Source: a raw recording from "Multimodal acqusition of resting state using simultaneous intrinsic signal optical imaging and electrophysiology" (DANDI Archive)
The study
Sensorimotor cortex of two anaesthetised squirrel monkeys was recorded at rest, over 35 sessions, with optical imaging and a 32-channel linear electrode array at the same time, so that spontaneous blood-related fluctuations can be compared with local neural activity.

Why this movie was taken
It is one recording of that collection, not chosen for what it shows, and may be uneventful. Adult male monkey CS, array in motor/premotor cortex, no stimulus, no dye. Left: still reference photo of the surface vessels, contrast-stretched and repeated in every frame. Right: reflectance change at 630 nm; mid-gray is none, darker usually means more deoxygenated hemoglobin, brighter less, a slow and indirect sign of neural activity. Single cells are not resolved. Harsh black-and-white speckle is likely glare, the electrode or noise. The authors' processed dR/R, apparently filtered to slow fluctuations, is shown at a fixed contrast of -0.019% to +0.019%, narrow enough for tiny changes to look strong. Excerpt of raw frames 1365-1684 of 1800 (2 per second), averaged in pairs to 1 s a frame, 0-159 s in clip time; 0.7 px smoothing; no motion correction by the preparers. Spatial scale not recorded; orientation may be rotated or mirrored. The electrical recording is not shown.

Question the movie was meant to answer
Does reflectance of the cortical surface fluctuate at rest, and if so where, when and in which direction?

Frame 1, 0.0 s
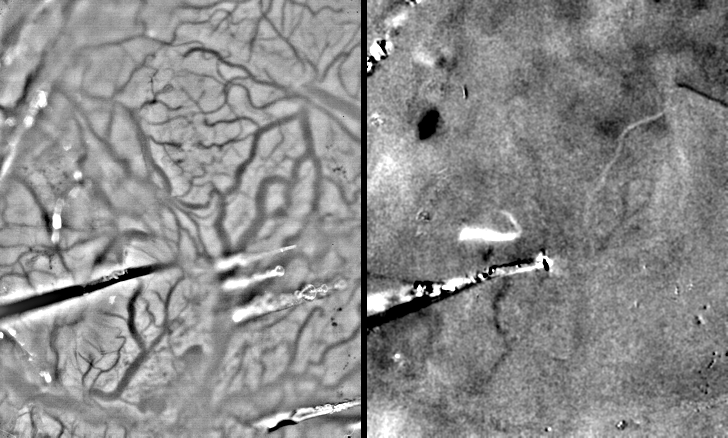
The system is the sensorimotor cortex of an anaesthetised squirrel monkey, where neurons, astrocytes and capillaries lie beneath a network of pial arteries and veins. Active neurons consume oxygen and, through neurovascular coupling, relax the smooth muscle of arterioles, so inflow normally rises and washes deoxyhemoglobin out into the veins. Arteriole walls also oscillate on their own, and slow hemoglobin waves near 0.1 Hz, possibly vasomotion, occur in human cortex (PMC6099526); slow blood-pressure waves add further swings. With no stimulus, the experiment asks how much the blood signal wanders by itself; this movie alone cannot assign a cause.

Signs here are relative: the processed signal averages to zero over the field in every frame, so a uniform change in cortical oxygenation would be invisible. At this moment the tissue shows weak, broad patches: slightly darker than the field average in the upper part, slightly brighter toward the left margin. The larger departures follow vessels. A branching surface vessel at upper right is brighter than the tissue, as is a short segment just above the electrode, whereas a thin vessel below the shaft and the upper border of the broad vessel at the far right edge are darker. Opposite signs suggest that vessels differ in saturation or caliber, although slight displacement of vessel walls could contribute. Artery and vein cannot be assigned with confidence. The compact dark spot at upper left matches no clear vessel, so I leave it unexplained. One frame gives no direction of change.

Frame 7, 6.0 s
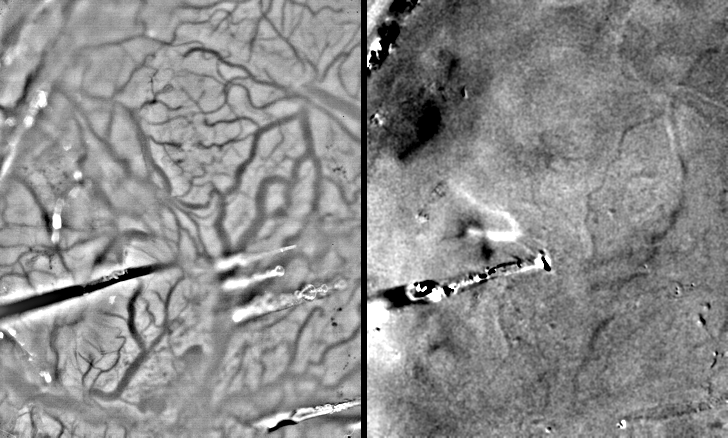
Several surface vessels are changing sign within seconds and out of step with one another, as expected of slow vascular oscillations with different timing. Above the electrode, the bright signal spreads from a short segment round the bend into the adjoining limb by about 3 s, and both limbs are still bright at 6 s. Blood in pial vessels usually travels much faster, although no scale is given to measure the speed, so a propagating change in wall tone and blood volume is more likely than one slug of oxygenated blood; slow filtering or a shifting vessel edge could also contribute.

From 4 to 6 s a dark hook appears across the left end of the lower limb. It follows a smooth curve of its own down to the shaft, and the reference photo has a faint vessel there, so this is probably a second vessel crossing the first and gaining deoxyhemoglobin or blood volume while the first remains bright.

At upper right, one branch goes from bright to dark while its neighbour brightens, then darkens in its lower part. The thin vessel below the shaft and the right-edge vessel lose their dark signals. Thus the opposite signs I noted earlier probably reflect phase rather than fixed differences in saturation. The tissue changes more gently, brightening near the left margin. The darkening at upper left has one sharp, straight edge, so it may not be tissue deoxygenation.

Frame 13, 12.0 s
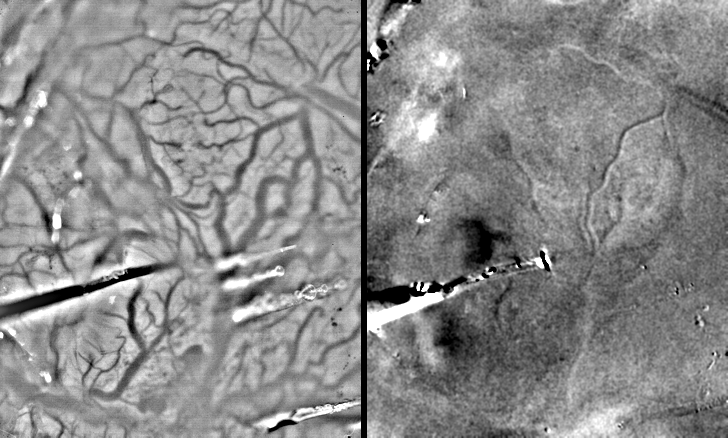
The vessel above the electrode completes its reversal, but two vessels are involved. The bright limbs fade by about 8 s and the lower one turns dark from about 9 s. The hooked vessel that crosses it darkened several seconds earlier, and its arch and shaft-side part thicken into a compact patch, strongest around 9-11 s, that spreads wider than the vessel. Tissue around the hook, probably its capillary bed, may therefore gain deoxyhemoglobin or blood volume as well. A second dark patch grows below the shaft. The shaft's lower edge is bright at the same time, so shadow or slight movement of brain against electrode could contribute there.

The upper-left area swings the other way, its darkness fading by 9 s and bright foci strengthening to 12 s. This reversal rules out a fixed blemish, but glare nearby keeps the cause uncertain.

At upper right, the right-edge vessel turns dark from 8 s and a thin upper vessel that runs into the same junction slowly brightens. The branch running down from the junction shows paired dark and bright edges, better explained by wall displacement or caliber change than by oxygenation. These vessels are out of step locally, but that says nothing about a brain-wide swing, which the field-wide zero average would have removed.

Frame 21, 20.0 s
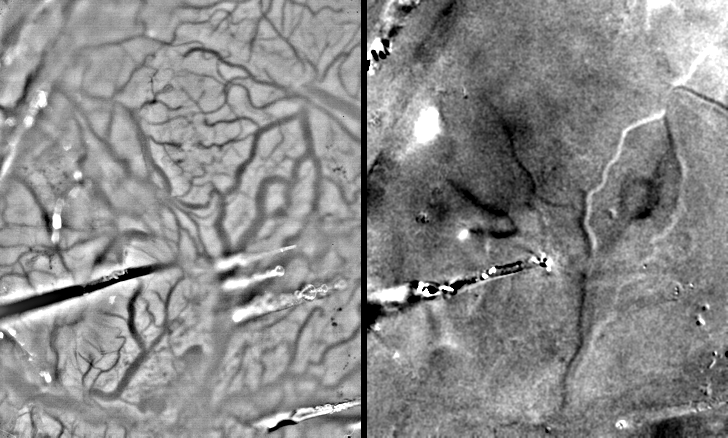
The vascular bed now shows neighbouring vessels and tissue with opposite signs. Along the branch descending from the upper-right junction, deoxyhemoglobin or blood volume probably falls: the branch brightens from about 17 s and is continuously bright by 19-20 s, as is the vessel beyond the junction. Its neighbour and the tissue enclosed between the two darken, as does the trunk farther down; the lower part of the bright branch and the trunk carry paired edges, so some vessel displacement is mixed in. The forked vessel at upper centre, which leads toward the electrode tip, also turns dark by 19 s together with surrounding tissue, which fits a local rise in deoxyhemoglobin better than wall displacement alone.

Above the electrode, the compact dark patch and the hooked vessel's shaft-side part fade between 13 and 17 s, while the two limbs joined at a bend darken and stay dark: the crossing vessels have changed roles. The patch below the shaft fades in the same seconds, and the shaft's bright lower edge shrinks, then partly reverses, so electrode shadow remains possible for that patch; the persistent signal of the limbs is more plausibly vascular.

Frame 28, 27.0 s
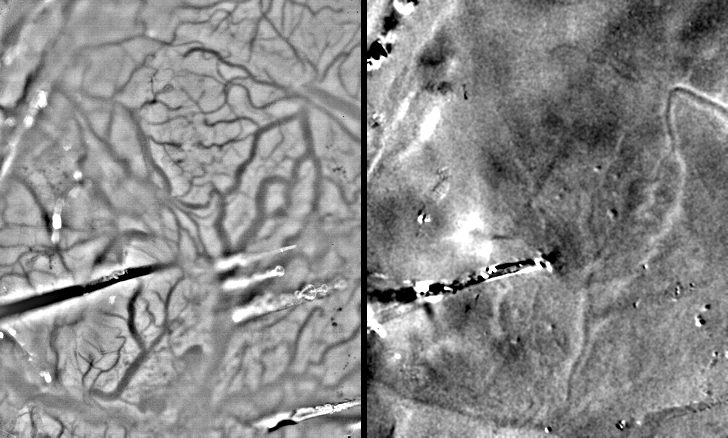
Neighbouring vessels continue to exchange phase. At upper right, the bright branch fades from 24 s and has almost lost its signal by 27 s, while its neighbour brightens, first in its lower half and by about 24 s up toward the junction. The tissue they enclose loses its darkness, and the trunk below turns from dark to bright. These changes fit falling deoxyhemoglobin or blood volume, perhaps from staggered wall tone, but a pattern of paired edges expected from a small shift of the cortex also builds over these seconds, strongest on the trunk and near the junction.

The forked vessel at upper centre loses its dark signal by 24 s, leaving broader dark tissue patches, while the upper-right corner tissue turns from bright to dark.

Above the electrode, the two dark limbs fade, so their darkening was transient too; the upper limb recovers first. From 24 s, a bright patch spreads beside them, over the hooked vessel and its shaft-side part and wider than either. Local washout of deoxyhemoglobin is possible, but as displacement is growing at the same time, movement or glare remains a serious alternative.

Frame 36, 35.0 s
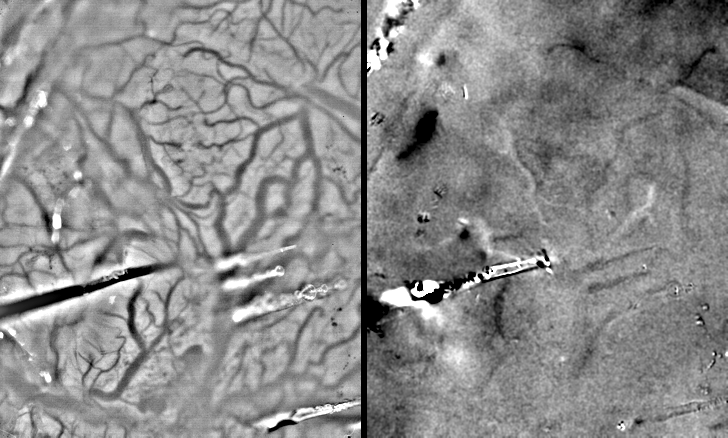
The cortical vessels first strengthen their opposing swings, then relax almost everywhere together. Around 30-32 s, the trunk below the upper-right branches and the forked vessel descending toward the electrode tip are bright, while the branch bordering the trunk's upper part and the upper-right corner tissue darken, consistent with local gain of deoxyhemoglobin or blood volume. Between 32 and 35 s most of these signals shrink, including the broad dark patches at upper centre and the lower-margin vessel. The paired-edge pattern of cortical displacement also peaks near 30 s and is nearly gone by 35 s, so the cortex settling back probably accounts for part of this near-synchronous loss, especially on the trunk; slow local tone may account for the rest.

Some sites do not follow: the thin upper vessel that joins the upper-right junction, bright at 12 s, darkens from about 27 s and stays partly dark, and a vessel below the shaft darkens by 34-35 s.

Above the electrode, the bright patch resolves at 32-34 s into two crossing vessels of opposite sign: the hooked one is bright along its arch and down to the shaft, while the lower limb it crosses is dark. Crossing vessels that differ this sharply argue for vessel-specific changes rather than a shadow over both. The hook turns dark at about 35 s. Dark lines beyond the tip match glare streaks in the reference, favouring movement there. The compact upper-left darkening grows steadily but follows no clear vessel.

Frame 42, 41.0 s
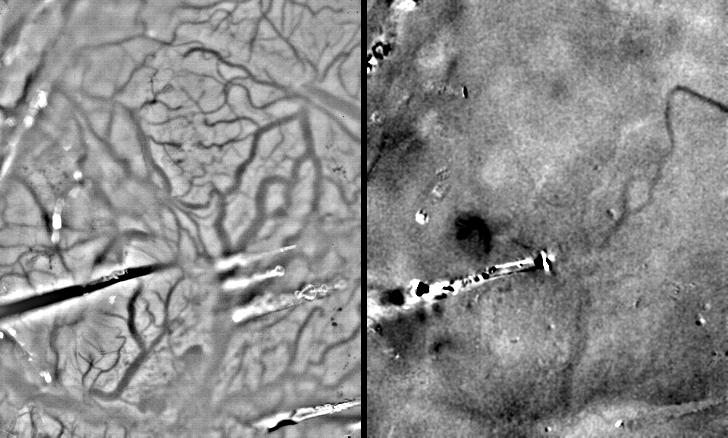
The two crossing vessels above the electrode again take opposite signs, about half a minute after they first did. The lower limb brightens at 36-39 s, with only a faint bright line round the bend, while the hooked vessel is dark on its shaft side from 35 s and along its arch from 37 s; at 40-41 s the hook broadens into a compact patch wider than the vessel as the limb loses its brightness. The pairing resembles 4-9 s, but the upper limb, bright then, stays dark or neutral now, so this is not a full repeat. Because two vessels in nearly the same place differ in sign, vessel-specific changes in tone or saturation fit better than movement; the broad patch may include nearby capillaries.

At upper right, darkening appears in the right-edge vessel by 37-38 s, passes the junction and reaches the formerly bright lower descending branch by 41 s, probably too slowly for pial flow. The neighbouring branch brightens, then fades. Much upper tissue brightens as these vessels darken, so tissue washout may coincide with greater deoxyhemoglobin or blood volume in larger vessels, although a field-wide zero average makes some opposition inevitable. The upper-left darkening largely disperses after 39 s.

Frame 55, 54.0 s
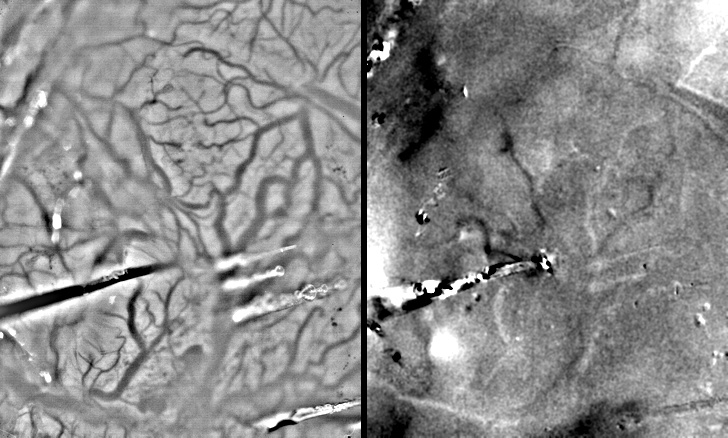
The cortical vessels go through a brief, coordinated swing, perhaps a change in flow or pressure that different vessels express differently. By 45 s two upper-right branches darken while the vessel between them and the trunk below brighten; this peaks around 47-48 s and is almost gone by 52 s. Dilating arterioles could hold more blood and darken while draining veins lose deoxyhemoglobin and brighten, but vessel identity is unproven and paired edges near the junction suggest some displacement, although the field as a whole moves little here.

Above the electrode, the compact patch shrinks after 43 s. The hooked vessel's shaft-side part turns bright from 42 s and dark again from 52 s, out of step with the lower limb, which is bright at 46-52 s and then darkens, so the crossing vessels keep separate timing. The thin vessel below the shaft is strongly bright until about 53 s, then weakens. The forked vessel darkens from about 49 s and is darkest near 54 s, some 34 s after its earlier dark phase; two dark phases do not make a cycle in a record filtered to slow fluctuations.

Upper-right corner tissue then brightens, suggesting local washout; brightening at the left margin lies too near glare to interpret.

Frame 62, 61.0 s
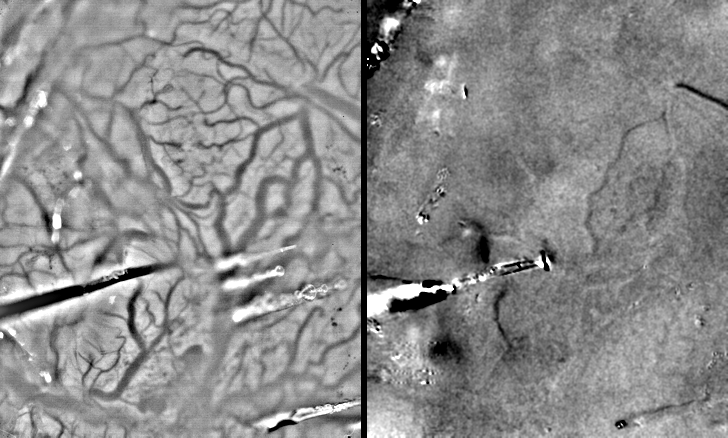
Deoxyhemoglobin or blood volume is being redistributed among small vascular territories while the broad tissue swing subsides. The forked vessel loses its dark signal between 56 and 59 s, just as the thin vessel below the shaft goes from bright to clearly dark. The latter darkens along the centre of its course without a matching bright edge, which fits added absorption, perhaps from dilation or falling saturation, better than displacement.

At upper right, one descending branch turns from faintly bright to dark by 59-61 s, while the right-edge vessel darkens strongly along its upper border. The corner tissue loses its brightness, so the washout suggested there was brief.

Above the electrode, the lower limb's segment nearest the bend goes from weakly dark to faintly bright, while the shaft-side part of the hooked vessel thickens into a compact dark patch by 58 s. Vessel and limb thus again carry opposite signs where they cross. This dark phase comes only about 18 s after the hook's previous one, so its timing is not regular. The patch below the shaft darkens by 60 s, where electrode shadow remains possible. The upper-left darkening gives way to bright foci near glare, still unexplained.

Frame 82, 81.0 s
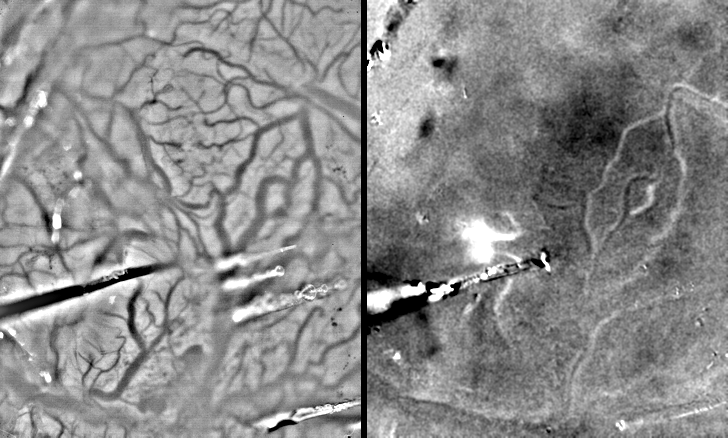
The cortical vessels pass from a mostly dark phase through a near-quiet moment into widespread brightening, probably a rise in flow that washes deoxyhemoglobin out, or a fall in their blood volume. Above the electrode, the hooked vessel's dark patch yields by 64-68 s to darkening of the lower limb; by 71 s most vessel and tissue signals are close to reference. The right-edge vessel turns bright by 74 s, then one descending branch by 78 s, and by 81 s both branches, an inner loop and the lower trunk. The vessel below the shaft reverses from dark to bright too.

Because both branches that darkened around 48 s now brighten with the trunk, the fixed arteriole-versus-vein split I suggested looks doubtful. A dark edge near the junction still suggests some displacement.

Upper-centre tissue darkens broadly by 81 s, without paired edges, so its capillary bed probably gains deoxyhemoglobin or blood volume; with the field average fixed at zero, the vessels' brightening could exaggerate this. Above the electrode, the hooked vessel's shaft-side part brightens first, from about 70 s, and the lower limb follows at 77-78 s; together they form a spreading bright patch by 81 s. The paired-edge displacement pattern is strongest near 76 s and has already eased as the patch peaks, so movement alone explains the patch poorly.

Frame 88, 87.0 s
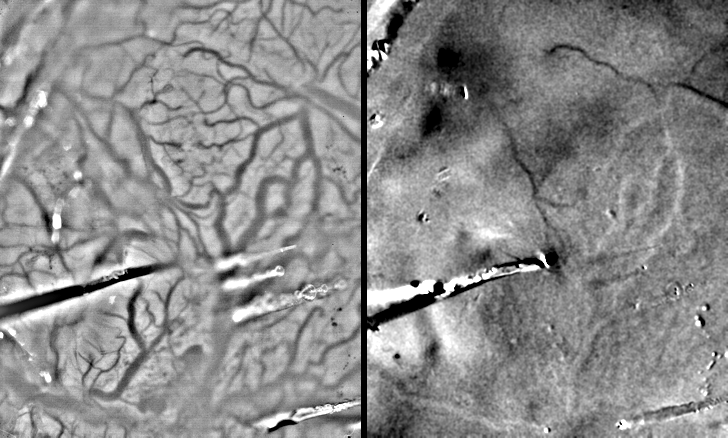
Thin cortical vessels now gain blood volume or deoxyhemoglobin while the larger vessels lose their brightening. The upper vessel that joins the upper-right junction darkens from 82-83 s and strengthens to 87 s. The forked vessel leading toward the electrode tip darkens from its fork at 83-84 s, then along its upper course by 87 s. Both are smooth dark lines without clear bright partners, favouring added absorption over displacement. The dark upper-centre tissue patch shrinks in the same seconds, as it would if dilating arterioles raised inflow and washed out its capillaries, though nothing here shows whether these vessels are arterioles or venules.

The descending branches, inner loop and lower trunk fade from 83 s; the right-edge vessel loses its brightness by 85 s and is dark at 87 s. The fork was also dark near 20 and 54 s, spacings of about 34 and 33 s; the upper vessel was dark near 31 s instead, so the two do not share one rhythm.

Above the electrode, the bright patch collapses after 84 s as the hooked vessel's shaft-side part turns dark. Tissue below the shaft brightens as the shaft's contrast shifts, so shadow or movement remains possible there. The upper-left dark spots acquire a diffuse halo, perhaps tissue deoxygenation, but lie near glare.

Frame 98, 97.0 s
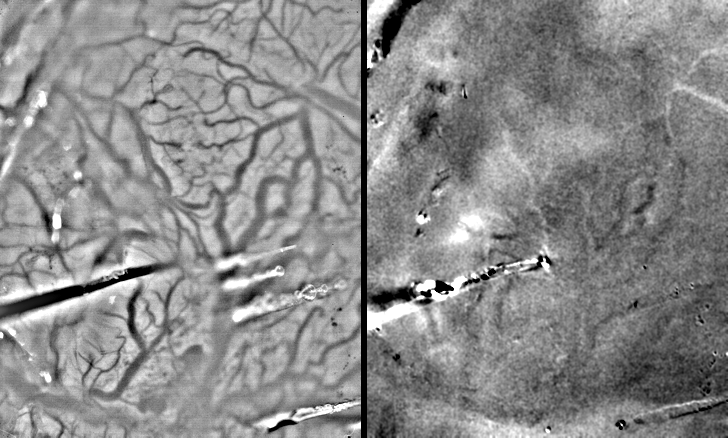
A darkening phase ends and most of it reverses within about 5 s, and cortical displacement accounts for part of both. The paired-edge pattern of a shift grows from 88 s, peaks near 91-92 s and has vanished by 97 s: the fork's lower limbs split into fine dark and bright lines, the glare streaks beyond the tip turn dark and the tip's shadow deepens, then all relax together. Where single lines persist, blood remains the better reading. The upper vessel stays dark to 92 s and is nearly gone by 95 s. The right-edge vessel lightens at 94-95 s and is bright by 97 s, when the corner tissue, darkest around 90-92 s, has brightened too, as falling deoxyhemoglobin or blood volume would produce.

The upper-centre tissue darkness contracts to a wedge between the arms of the forked vessel, peaks at 90-92 s, then gives way to a broad bright band. Because this wedge darkened alongside its vessels, the immediate washout I proposed is too simple; washout may follow vessel dilation by several seconds. Tissue within the right-hand loops instead darkens by 97 s.

Above the electrode, the hooked vessel's shaft-side part forms a compact dark patch at 87-92 s beside the bright lower limb, again opposite signs in crossing vessels, and vanishes by 97 s. The vessel below the shaft darkens along its centreline to 93 s and then fades, more like added absorption than displacement.

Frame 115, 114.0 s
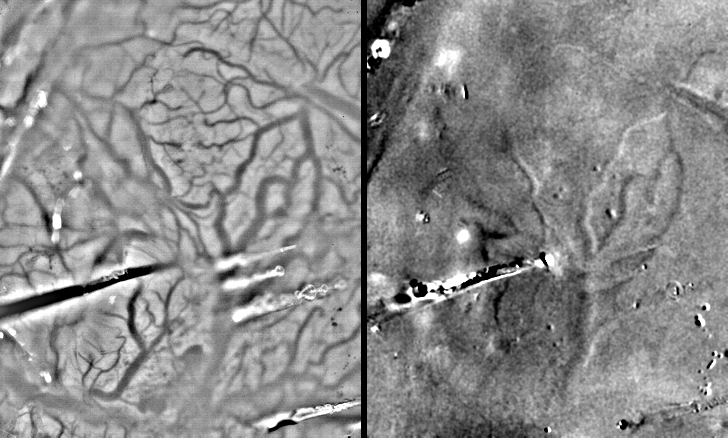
The vascular bed runs through another swing, then the signature of brain movement overlays it. By 100 s the forked vessel and the vessel below the shaft brighten along their lengths, consistent with falling blood volume or deoxyhemoglobin. The fork fades by 106 s; the lower vessel reverses to clearly dark by 111 s, about 18 s after its last dark phase. The right-edge vessel turns dark by 106 s, as darkness within the right-hand loops disperses.

Above the electrode, the lower limb darkens from 96 s and a compact dark patch forms beyond its left end at 101-105 s. The hooked vessel does the opposite: its shaft-side part brightens from 96 s and its arch from 104 s, so that it borders the dark patch as a bright curve. By 111 s this too has reversed, leaving a bright spot flanked by the dark shaft-side part of the hook. The two crossing vessels thus exchange sign once more, with the hook bright this time where it was dark at 4-9 and 38-41 s.

From 108 s, the descending branches and trunk acquire matched bright and dark edges, as does the fork by 111 s, while paired specks multiply. This probably reflects a small displacement of the cortex, so I would not read these edges as oxygenation. The broader darkening below the shaft at 114 s could still be a tissue response.

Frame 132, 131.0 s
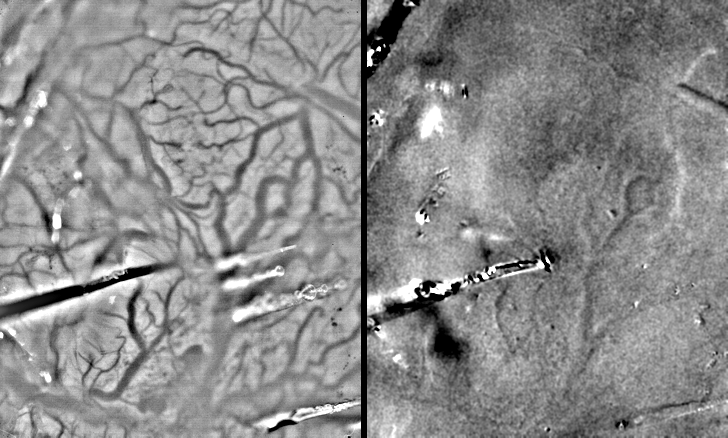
The cortical tissue above the electrode goes through its most extensive darkening yet, probably a local rise in blood volume or deoxyhemoglobin. Between 114 and 120 s the bright spot gives way to a broad dark patch with both limbs and the bend dark; by 125 s its centre clears first, leaving the limbs outlined, and by 131 s a bright segment replaces it. The patch stays strong to 122 s while the paired edges on the descending branches and fork largely subside, so whole-cortex displacement alone explains it poorly. Another dark patch, below the shaft's base, grows from about 118 s and persists after the upper one vanishes, so the two are not one event; shaft shadow remains possible for the lower one.

Elsewhere, the vessel below the shaft turns bright at 117-120 s and dark again by 126 s, and the fork's bright lines fade and darken by 128 s. Both descending branches brighten at 125-128 s, then weaken; the right-edge vessel goes from bright to dark by 131 s. Dark borders beside the branches still suggest wall movement or caliber change. The upper-left bright streak shortens after 122 s, unexplained.

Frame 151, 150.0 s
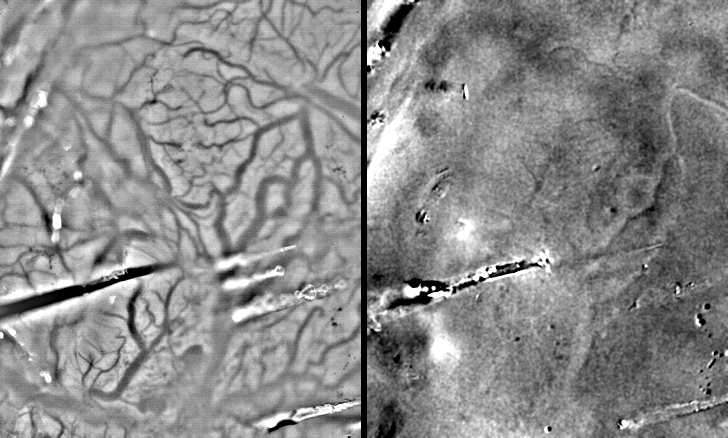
The cortical vessels around the electrode pass through a strong brightening, probably constriction that lowers their blood volume, or faster inflow that lowers deoxyhemoglobin. Above the shaft, the upper limb turns bright first, at about 129 s, and the lower limb about a second later, so this time nothing advances from the lower limb round the bend; both are fully bright by 134-140 s. The hooked vessel's shaft-side part joins them from 134 s, which makes the brightness spill toward the shaft, then turns dark at 144 s while the lower limb stays bright to 149 s. By 150 s only a diffuse bright spot remains. The thin vessel below the shaft brightens along its length at 137-140 s and fades with them. The limbs stay bright after the shaft's contrast has reversed, and displacement is small here, so movement explains them poorly. The dark patch below the shaft's base instead vanishes with that reversal and turns bright, making shaft shadow or movement its likelier cause.

At upper right, both descending branches darken, most strongly near 141 s, then fade. The right-edge vessel's dark line lies on its upper border at 134 s and on its lower border by 144 s, and its middle is bright by 150 s, so caliber change or displacement is mixed into its signal. A crescent of tissue along the upper margin and beside the upper-right branch darkens by 148-150 s, without paired edges, probably from capillary deoxyhemoglobin or blood volume rising; upper-centre tissue within it stays near reference.

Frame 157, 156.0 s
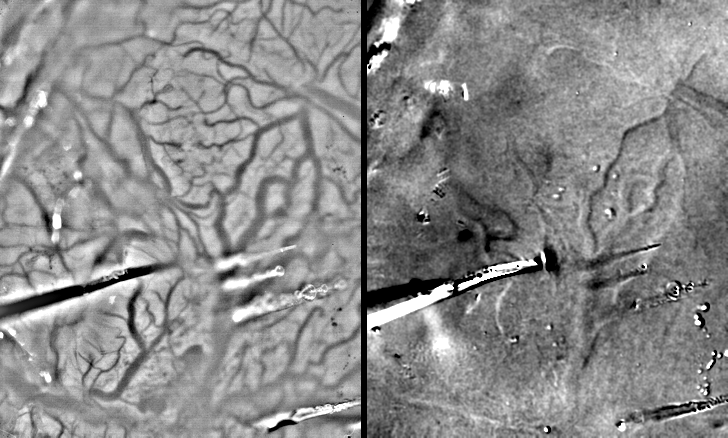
The vessel above the electrode switches into a darkening phase, probably from dilation or rising deoxyhemoglobin, and movement soon overlaps it. The lower limb turns dark from 150-151 s, the bend by 152-153 s and the upper limb by 153-155 s, a spread of about 2 s, as the bright spot gives way to a compact dark one. The hooked vessel turns dark last, at about 155 s. This starts before the shaft's strong contrast reversal at 153-154 s and while the paired-edge pattern is still weak, so movement probably does not initiate it, although the tip shadow and dark glare streaks by 156 s show that movement or lighting contributes later.

At upper right, one descending branch darkens from 152 s while its neighbour loses brightness, and the right-edge vessel turns dark along its upper border. Bright borders beside the darkened branch leave displacement possible.

The tissue crescent along the upper margin loses its darkness by 154 s, suggesting capillary washout as larger vessels darken. The upper vessel within it turns bright from 153 s. The forked vessel, dark near 20, 54 and 87 s, was not dark at 120 s and is not dark now, so its spacing of about 33 s did not persist.

